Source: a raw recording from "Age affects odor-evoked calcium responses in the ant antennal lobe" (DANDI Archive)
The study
The authors image calcium in the antennal lobe of living clonal raider ants (Ooceraea biroi) given general odorants, alarm pheromones or paraffin oil solvent, and ask whether odour coding differs between young, nurse-like and older, forager-like ants.

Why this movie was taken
It is one of many recordings across ages, odours and two concentrations (3% and 48%), not chosen for what it shows. This is a 61-day-old worker given 3% ethylpyrazine, a general odorant, triggered from 2.4 to 7.4 s. GCaMP6s (brighter when calcium rises) is in Orco-positive olfactory sensory axons in the glomeruli. Right antennal lobe, two-photon; up is lateral, right is anterior. Top row: mean of 4 planes 25-70 µm deep; bottom row: mean of 4 planes 85-130 µm deep. Left: fluorescence, contrast set per row. Right: change from the mean of the first 3 volumes (dark grey none, brighter a rise, black a fall). 40 volumes, 1.21 s apart, 0 to 47.18 s; pixels 0.385 µm. Only 8 of 33 planes are used, so some glomeruli are missed. Planes are aligned in x and y only: depth shifts can cause flicker or bright and dark mottling, and bleaching slow dimming.

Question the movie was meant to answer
Does calcium in the glomeruli change around the odour pulse, and if so where, when and for how long?

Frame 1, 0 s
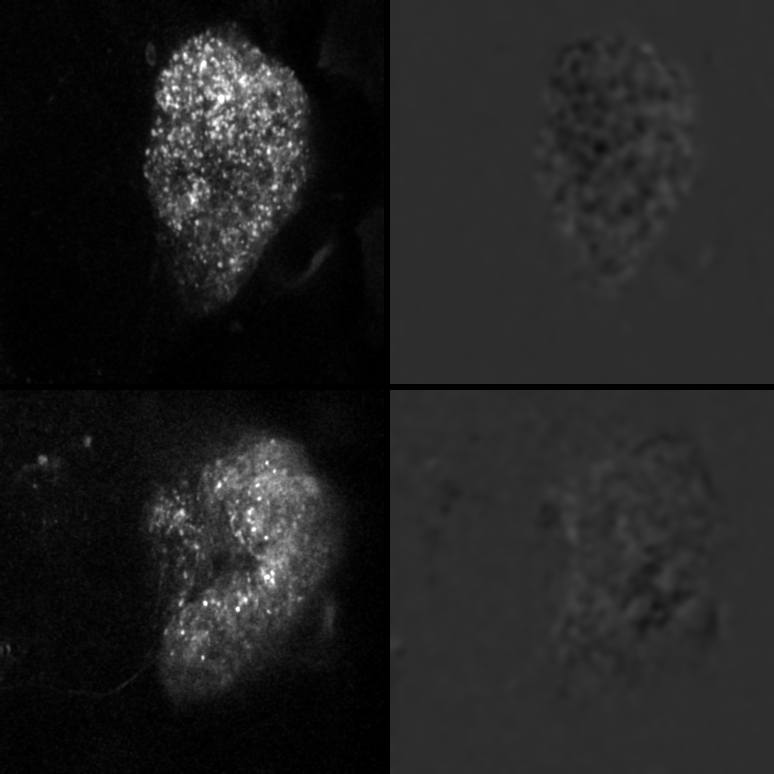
The antennal lobe is the ant's first odour-processing centre, and here we see its input: axon terminals of olfactory sensory neurons whose cell bodies lie in the antenna. Each neuron typically uses one odorant receptor paired with the shared co-receptor Orco, and axons with the same receptor generally converge on one glomerulus; clonal raider ants have roughly 500. When an odour opens these receptor channels, spikes travel to the terminals, calcium enters through voltage-gated channels and drives transmitter release onto projection and local neurons. GCaMP6s reports that presynaptic calcium. The test is whether 3% ethylpyrazine recruits a specific set of glomeruli in this old worker, and how long they stay active.

At 0 s the odour is still 2.4 s away and the lobe is at rest. Labelled axons fill the superficial lobe with dense bright puncta, probably terminal swellings or clumped indicator, so resting brightness is not evidence of activity. Deeper, the innervated neuropil curves around a dimmer core, probably poor in these axons. The change map shows only fine mottling, with a slightly darker patch in the anteromedial deep lobe. This volume is itself part of the baseline, so that patch is more likely small movement or noise than a calcium fall. No glomerulus stands out as active.

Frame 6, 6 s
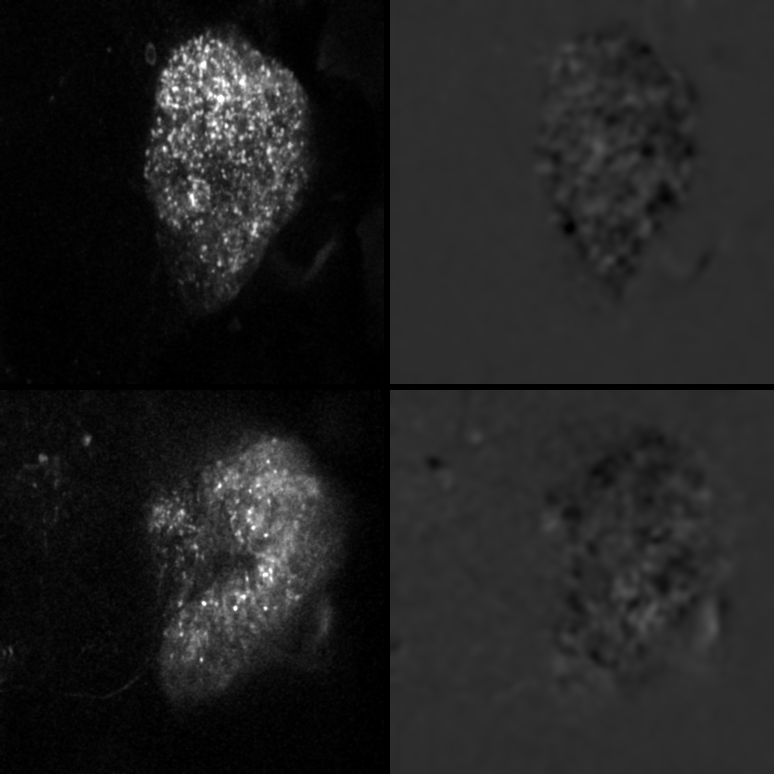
The sensory terminals show no convincing odour response so far, although ethylpyrazine has been triggered for about 3.6 s. GCaMP6s should report a strong, sustained burst of presynaptic calcium within that time, yet no compact, glomerulus-sized patch appears and then persists in either depth range.

The anteromedial deep lobe now looks slightly raised, but the same area was similarly raised just before the odour and lowered at about 5 s. A structure just outside the lobe brightens with it, so tissue movement in depth is likelier than axon firing. At about 4 s, paired light and dark rims also followed the lobe's anterior border and its deep core, as a brief shift would produce. Scattered dark spots across both depths therefore do not show inhibition of the axons.

Ethylpyrazine at 3% may recruit few receptor types, or recruit them weakly. A responding glomerulus could also lie in an unsampled plane or be diluted by averaging, and odour may reach the antenna late.

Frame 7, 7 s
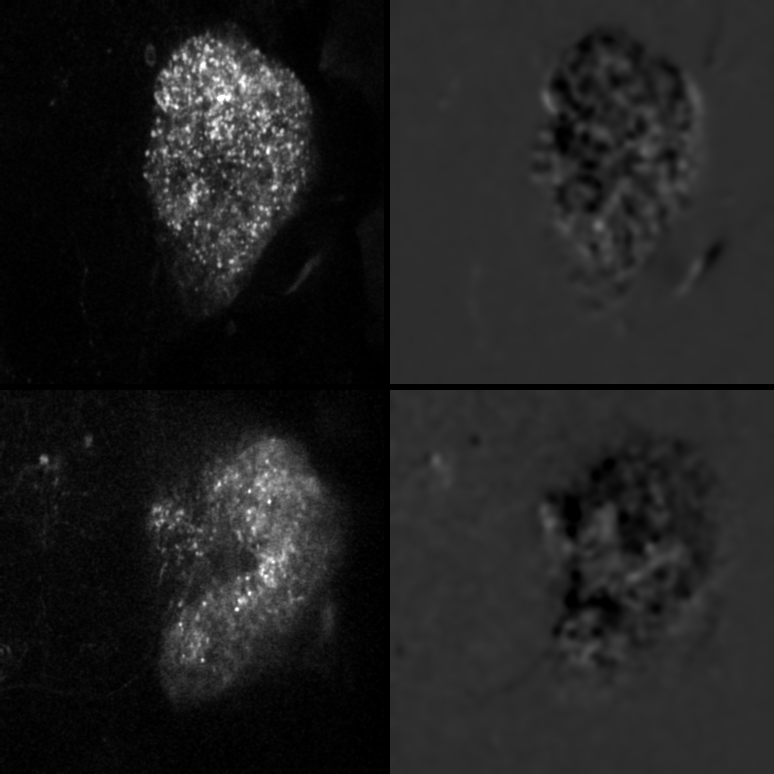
The antennal lobe has shifted as a whole, probably mainly in depth, so this volume cannot show a calcium response by itself even though the odour is nearly at its end (7.4 s). Both depth ranges change together. Rises and falls lie side by side along the lobe's borders, and the structure just outside its anteromedial edge brightens at one end and darkens at the other, as a displaced object would. The brain probably moved with muscle contraction, gut movement or haemolymph pumping; whether ethylpyrazine provoked this is unknown, since similar rims appeared at about 4 s.

In the deep lobe, a compact patch near the posterior side of the dim core is raised to about glomerular size, but it sits beside strong darkening, so axons moving into the plane explain it as well as firing does. True presynaptic calcium should outlast the shift, staying in the same glomerulus once the tissue settles. The dark areas likewise do not show silenced axons.

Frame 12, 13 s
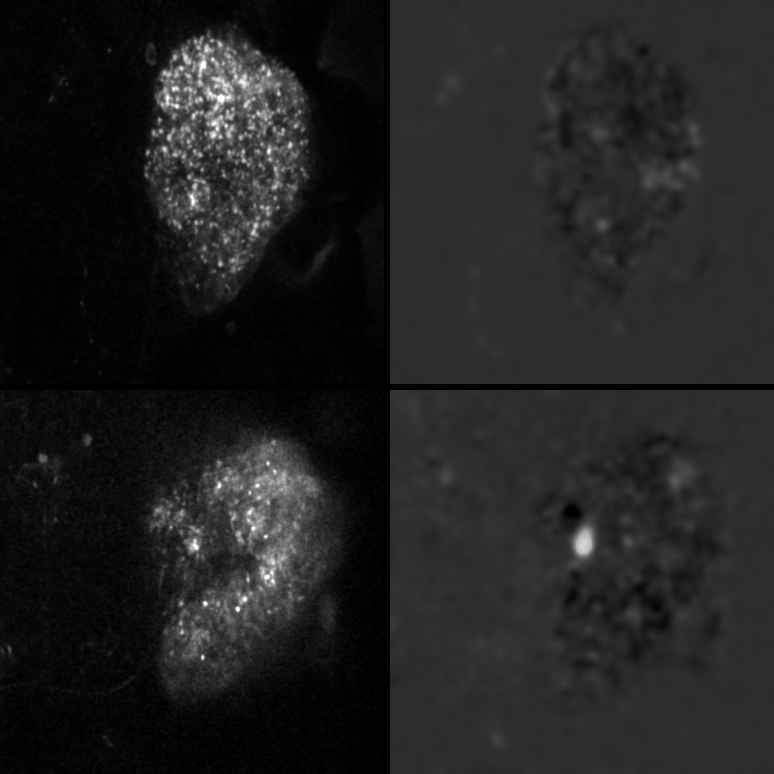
One compact, glomerulus-sized group of sensory axon terminals in the posterior part of the deep lobe, beside the dim core, has raised its presynaptic calcium: the strongest response so far. It is absent at 10 s, up by about 40% at 11 s, and roughly doubled by 12 s. It stays in place at 13 s, after most of the movement rims have faded, and the same terminals now stand out in raw fluorescence, so a depth shift cannot easily explain it. The broader raised area seen at 7 s had faded by 10 s, so it was probably movement.

Such a restricted rise fits axons sharing one receptor being driven to fire. However, it starts about 2.5 to 3.5 s after the trigger ended, too late for GCaMP6s kinetics alone; slow odour arrival or spontaneous firing could explain this.

A second, much weaker patch in the anterolateral deep lobe rises from about 10 s and stands at 10 to 15% through 13 s. It and a faint rise along the anterior superficial rim need to persist. The dark neighbour, visible since 7 s, darkened before the glomerulus lit up, so it is more likely displacement than inhibition by these axons.

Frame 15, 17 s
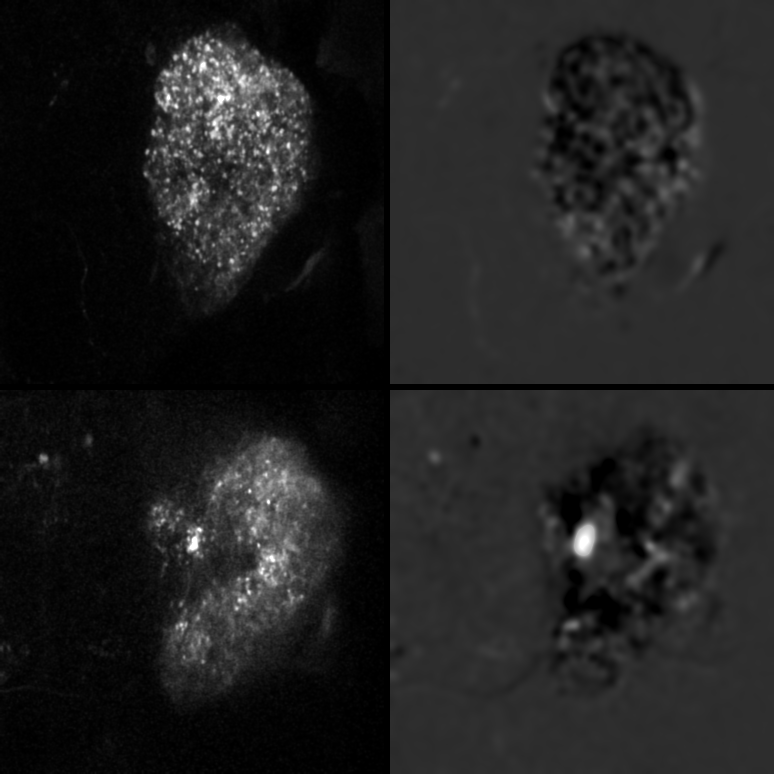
The same posterior deep glomerulus keeps its presynaptic calcium high and is still climbing: its signal has nearly doubled since 13 s, from about 110 to 210% above rest, without moving off its site. This activity has now lasted about 6 s and continues nearly 10 s after the trigger ended. A single brief burst should already be fading in GCaMP6s, so these axons are probably still firing, either because odour lingers at the antenna or because the receptor neurons fire on without it. The late start still leaves the link to ethylpyrazine unproven.

The lobe shifts again from 15 s, so part of the extra brightness may be movement. Broad dark areas and a thin raised streak follow the deep neuropil's edges, and a spot outside the lobe gains a dark partner. The glomerulus's dark neighbour merges with this pattern, weakening the case for inhibition. The faint anterior superficial rise remains along the lobe's rim, but it appeared with the shift at 7 s and is probably displacement. The anterolateral deep patch changes outline yet stays 15 to 20% above rest through the shift, as a weakly active second glomerulus would.

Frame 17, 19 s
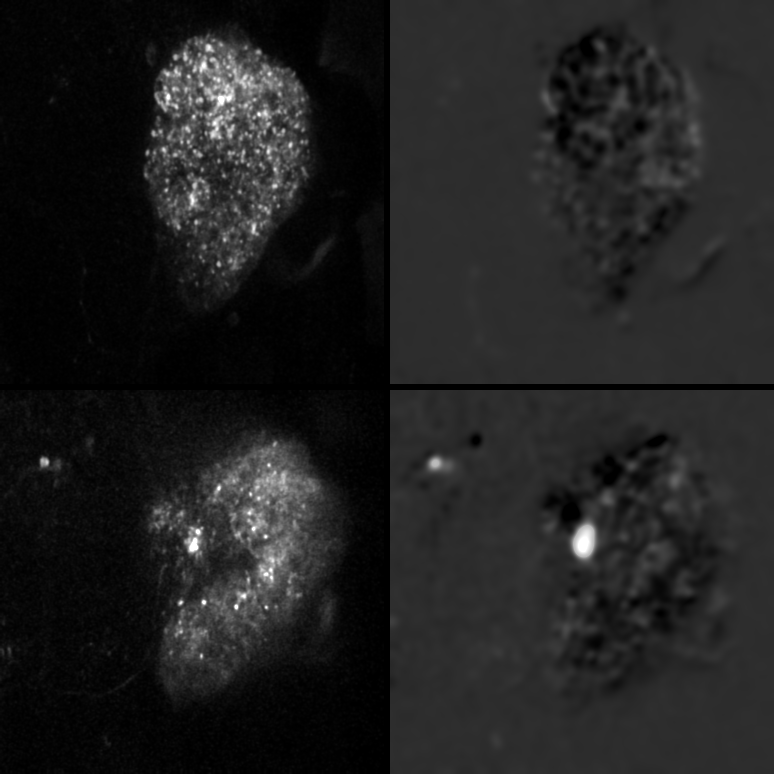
The posterior deep glomerulus keeps raising its presynaptic calcium while the tissue around it settles. Its axon terminals stay in place from 17 to 19 s and gain a little more brightness, about 210 to 225% above rest, whereas the broad dark areas and thin raised streak in the rest of the deep lobe largely fade. Movement therefore contributes little to this signal. The climb has slowed about 8 s after it began but has not stopped, as expected if continued firing is bringing calcium entry toward balance with extrusion. That makes a prolonged receptor drive or self-sustained firing likelier than one brief burst, but does not show which, or that ethylpyrazine is the cause.

The glomerulus's dark neighbour outlasts the broad darkening, so it is not simply part of that passing pattern. Yet the lateral border stays dark and the spot outside the lobe is brighter beside its dark partner, so some displacement remains and inhibition is still unproven. The anterolateral deep patch is weak but still about 15 to 20% above rest on the same site, consistent with a second, faintly active glomerulus.

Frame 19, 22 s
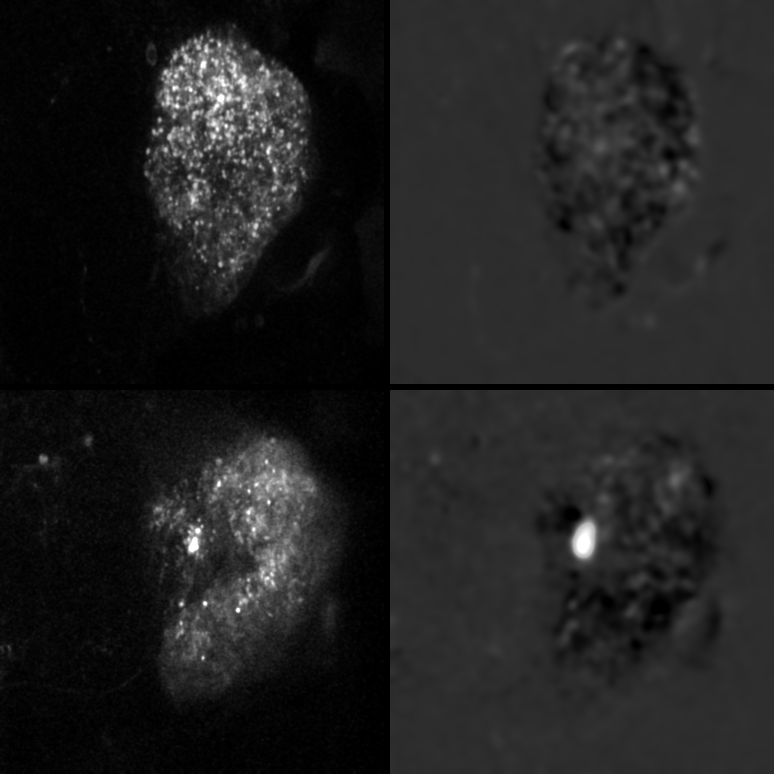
The posterior deep glomerulus still holds high presynaptic calcium about 11 s after its rise began and nearly 15 s after the trigger ended. Its terminals are slightly brighter than at 19 s, about 240% above rest, and hardly change from 21 to 22 s, supporting a plateau kept up by continued firing. The spot outside the lobe and its dark partner have almost disappeared, so tissue on that side is probably back near its baseline position. Because the glomerulus does not fade with them, this is the best evidence yet that its signal is calcium and not displacement.

The dark neighbour shrinks as that displacement resolves, so movement explains much of it. A small core remains against the active glomerulus, and could be residual displacement or a real calcium fall.

The weak anterolateral deep rise keeps its place and its size, about 20% above rest, from 19 to 22 s while the tissue moves. That steadiness makes a weakly active second glomerulus likely. Dark mottling along the medial deep lobe and the shifting superficial pattern show that the tissue is not completely still.

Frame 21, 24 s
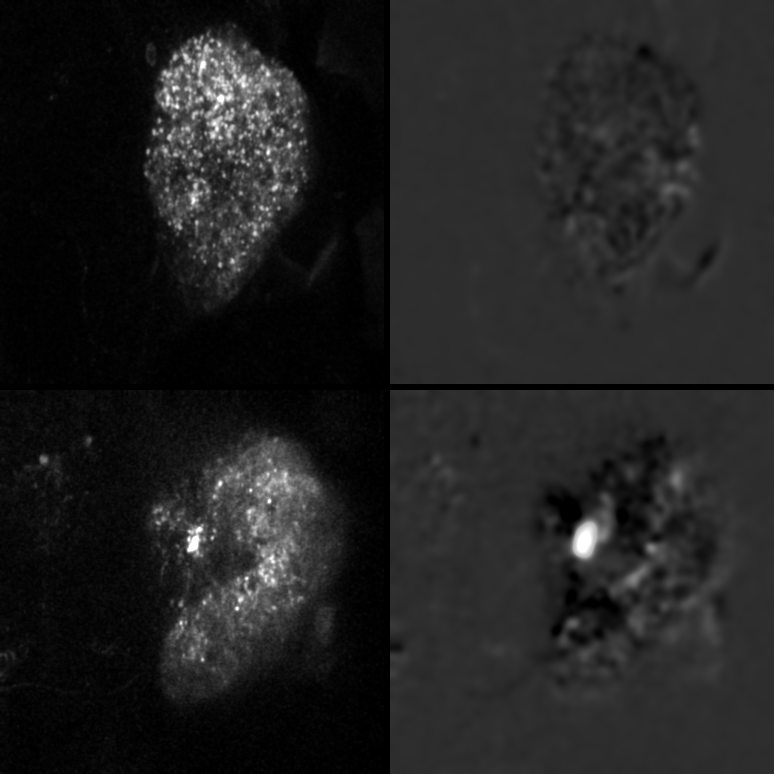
The posterior deep glomerulus holds its presynaptic calcium high through another tissue shift, about 13 s after its rise began and nearly 17 s after the trigger ended. Its axon terminals stay bright in raw fluorescence, about 3.3 times their resting level, with no decline, so whatever drives them, lingering odour or self-sustained firing, probably continues.

The deep lobe begins to move again at 23 s and more strongly at 24 s. Dark areas spread laterally and medially while a raised streak returns along the edge of the dim core, much as at 15 to 17 s. The glomerulus's dark neighbour enlarges with this shift after shrinking at 22 s, which favours displacement over inhibition. A faint raised tail on the glomerulus's anterior side grows at the same time, so it is probably the edge of the same active terminals moving into the planes and not newly recruited axons.

The anterolateral rise narrows but keeps its place and strength, about 20 to 25% above rest, despite the shift. It behaves like a weakly active second glomerulus. Superficial darkening largely fades, so it was not a lasting calcium fall.

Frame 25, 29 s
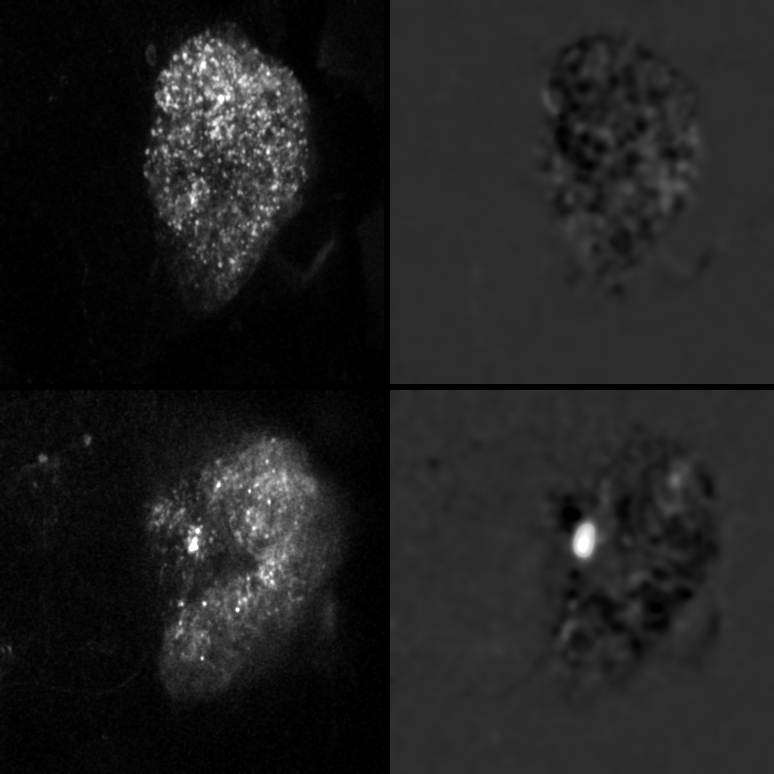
The posterior deep glomerulus still holds high presynaptic calcium about 18 s after its rise began and nearly 22 s after the trigger ended, but it may now be starting to come down. Its terminals stay on the same site in raw fluorescence, while the strongest part of the rise looks slightly smaller and less intense than at 24 s. Such a slow decline would fit axons firing less often, with calcium extrusion gradually winning. A small depth shift or bleaching could look similar, so it needs to continue.

Tissue movement peaks again near 27 s, when the structure outside the anteromedial edge brightens, then eases by 29 s as the raised streak fades. The compact dark neighbour survives this, so a real calcium fall remains possible, though residual displacement is not excluded.

The anterolateral deep rise keeps its place throughout, strengthening the case for a weakly active second glomerulus, but a dark rim now lies anterior to it. Superficial darkening strengthens at 28 s and partly eases by 29 s, too variable to show silenced axons.

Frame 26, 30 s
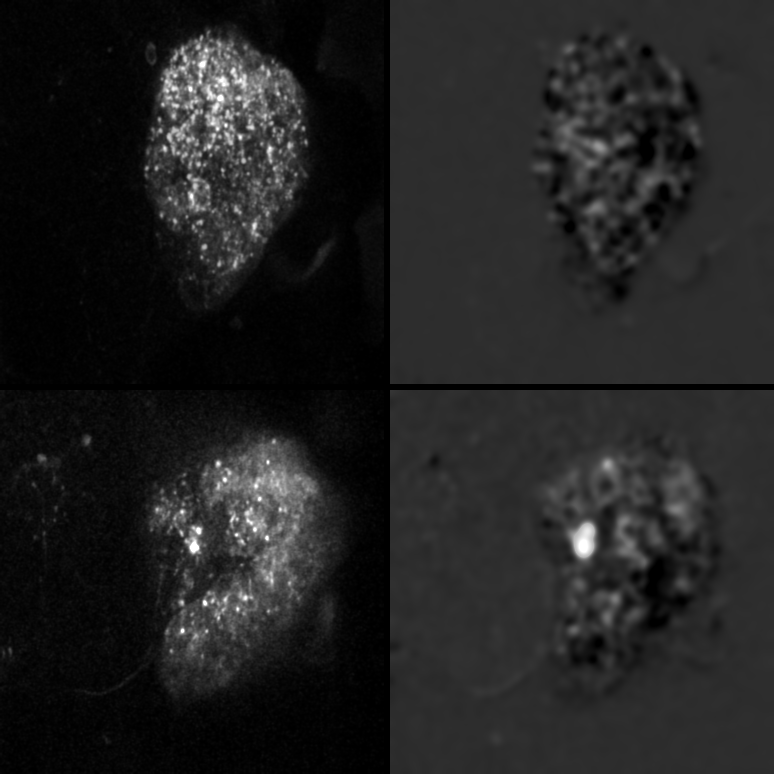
The whole antennal lobe jumps to a new depth within one 1.2 s volume, so most changes at 30 s are displaced tissue and not new axon firing. Both depth ranges become mottled together, and a thin process posteromedial to the deep lobe sharpens in raw fluorescence, as if it had moved into the sampled planes. The many raised patches now scattered through the deep lobe, including a ring at its lateral side, appear at once beside strong darkening, so they do not show broad recruitment of glomeruli.

The posterior deep glomerulus stays bright on its site, about 19 s after its rise began, so presynaptic calcium is still high. Its newly two-lobed outline probably reflects a different slice through the same terminals; whether calcium is declining cannot be judged here.

Its compact dark neighbour disappears with this shift, so displacement now explains it better than the calcium fall I left open at 29 s. The anterolateral patch blends into broader brightening as tissue moves, but its own site stays about 20% above rest, unchanged from 29 s, so this volume neither strengthens nor weakens the case for a second active glomerulus.

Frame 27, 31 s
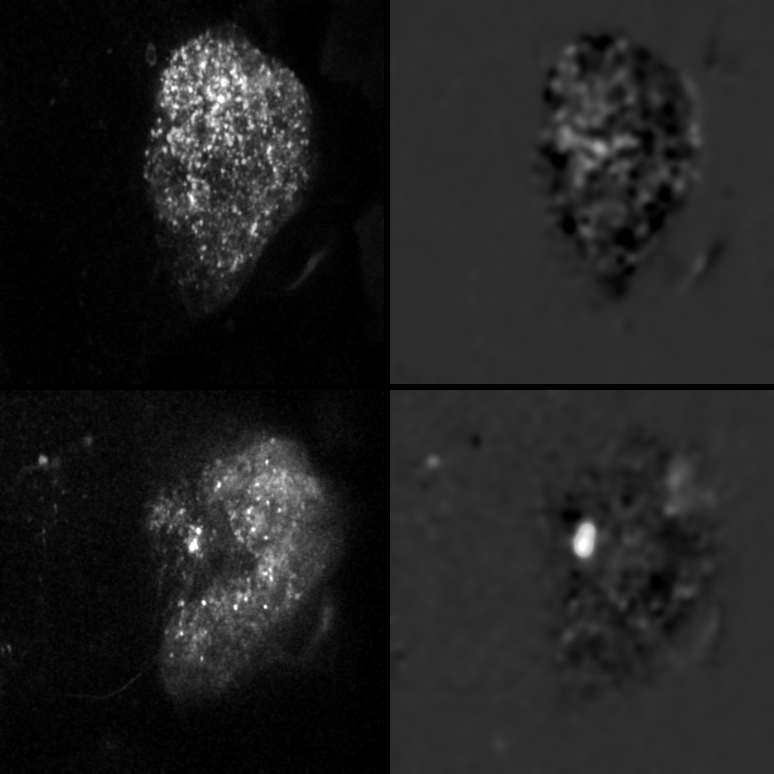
The posterior deep glomerulus keeps its presynaptic calcium high about 20 s after the rise began, while much of the deep lobe slips back from its sudden displacement. The scattered raised patches and the lateral ring vanish within one volume, too quickly for GCaMP6s to decay from strong calcium rises, confirming that they were moved tissue and not recruited axons. The active terminals remain bright on their site and regain a more single outline, so the two lobes at 30 s were probably a different slice. With the tissue back near its position at 22 and 29 s, the glomerulus is dimmer than at either time, about 2.6 times rest against 3.2 and 2.9. Calcium is therefore probably declining slowly, as if these axons were firing less.

The return is incomplete: the superficial lobe stays mottled, paired rims mark the structure beyond its anteromedial edge, and the spot outside the deep lobe again has a dark partner.

The compact dark neighbour reappears as the tissue returns, which ties it to position. The anterolateral rise also survives at about 20%, supporting a weakly active second glomerulus.

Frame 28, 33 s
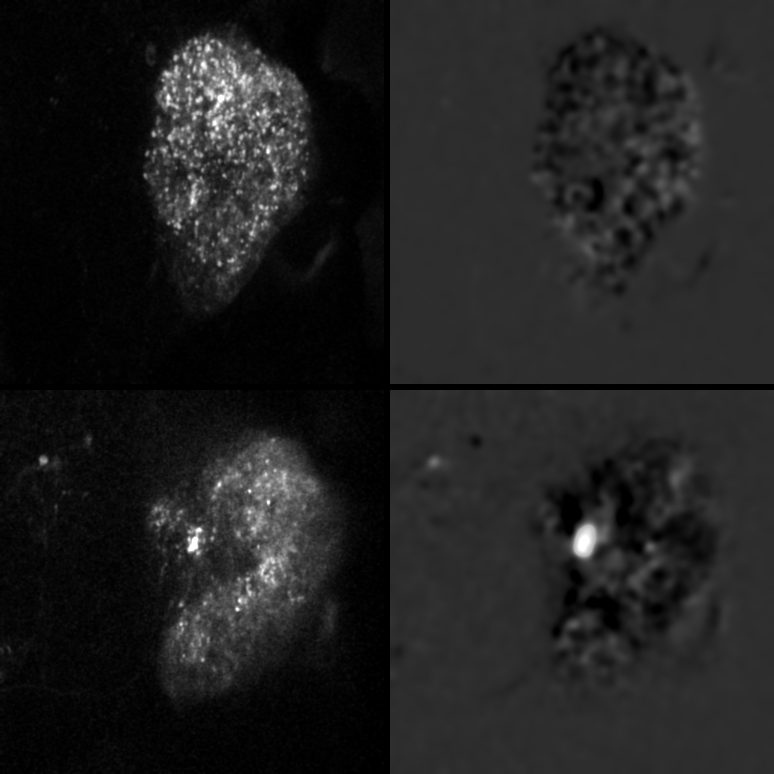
The posterior deep glomerulus keeps its presynaptic calcium high about 22 s after its rise began and some 25 s after the trigger ended. Its terminals stay on the same site in raw fluorescence and brighten again, to about 2.9 times rest, as the tissue around them shifts. This partial rebound is probably a fuller slice through the same terminals: with the tissue similarly placed at 21 and 24 s they reached about 3.3 times rest, and 3.0 at 28 s. The slow decline suspected at 29 s therefore still fits, although firing must continue to hold calcium this high.

The lobe has not settled. Superficial mottling weakens, but dark patches spread through the deep lobe and the thin posteromedial process fades from the sampled planes, so the two depths are probably affected differently by the same movement. The dark neighbour enlarges and the faint anterior tail returns, as at 24 s, again favouring displacement over inhibition or newly recruited axons. The anterolateral rise narrows and weakens slightly, to about 15% above rest, but keeps its site.

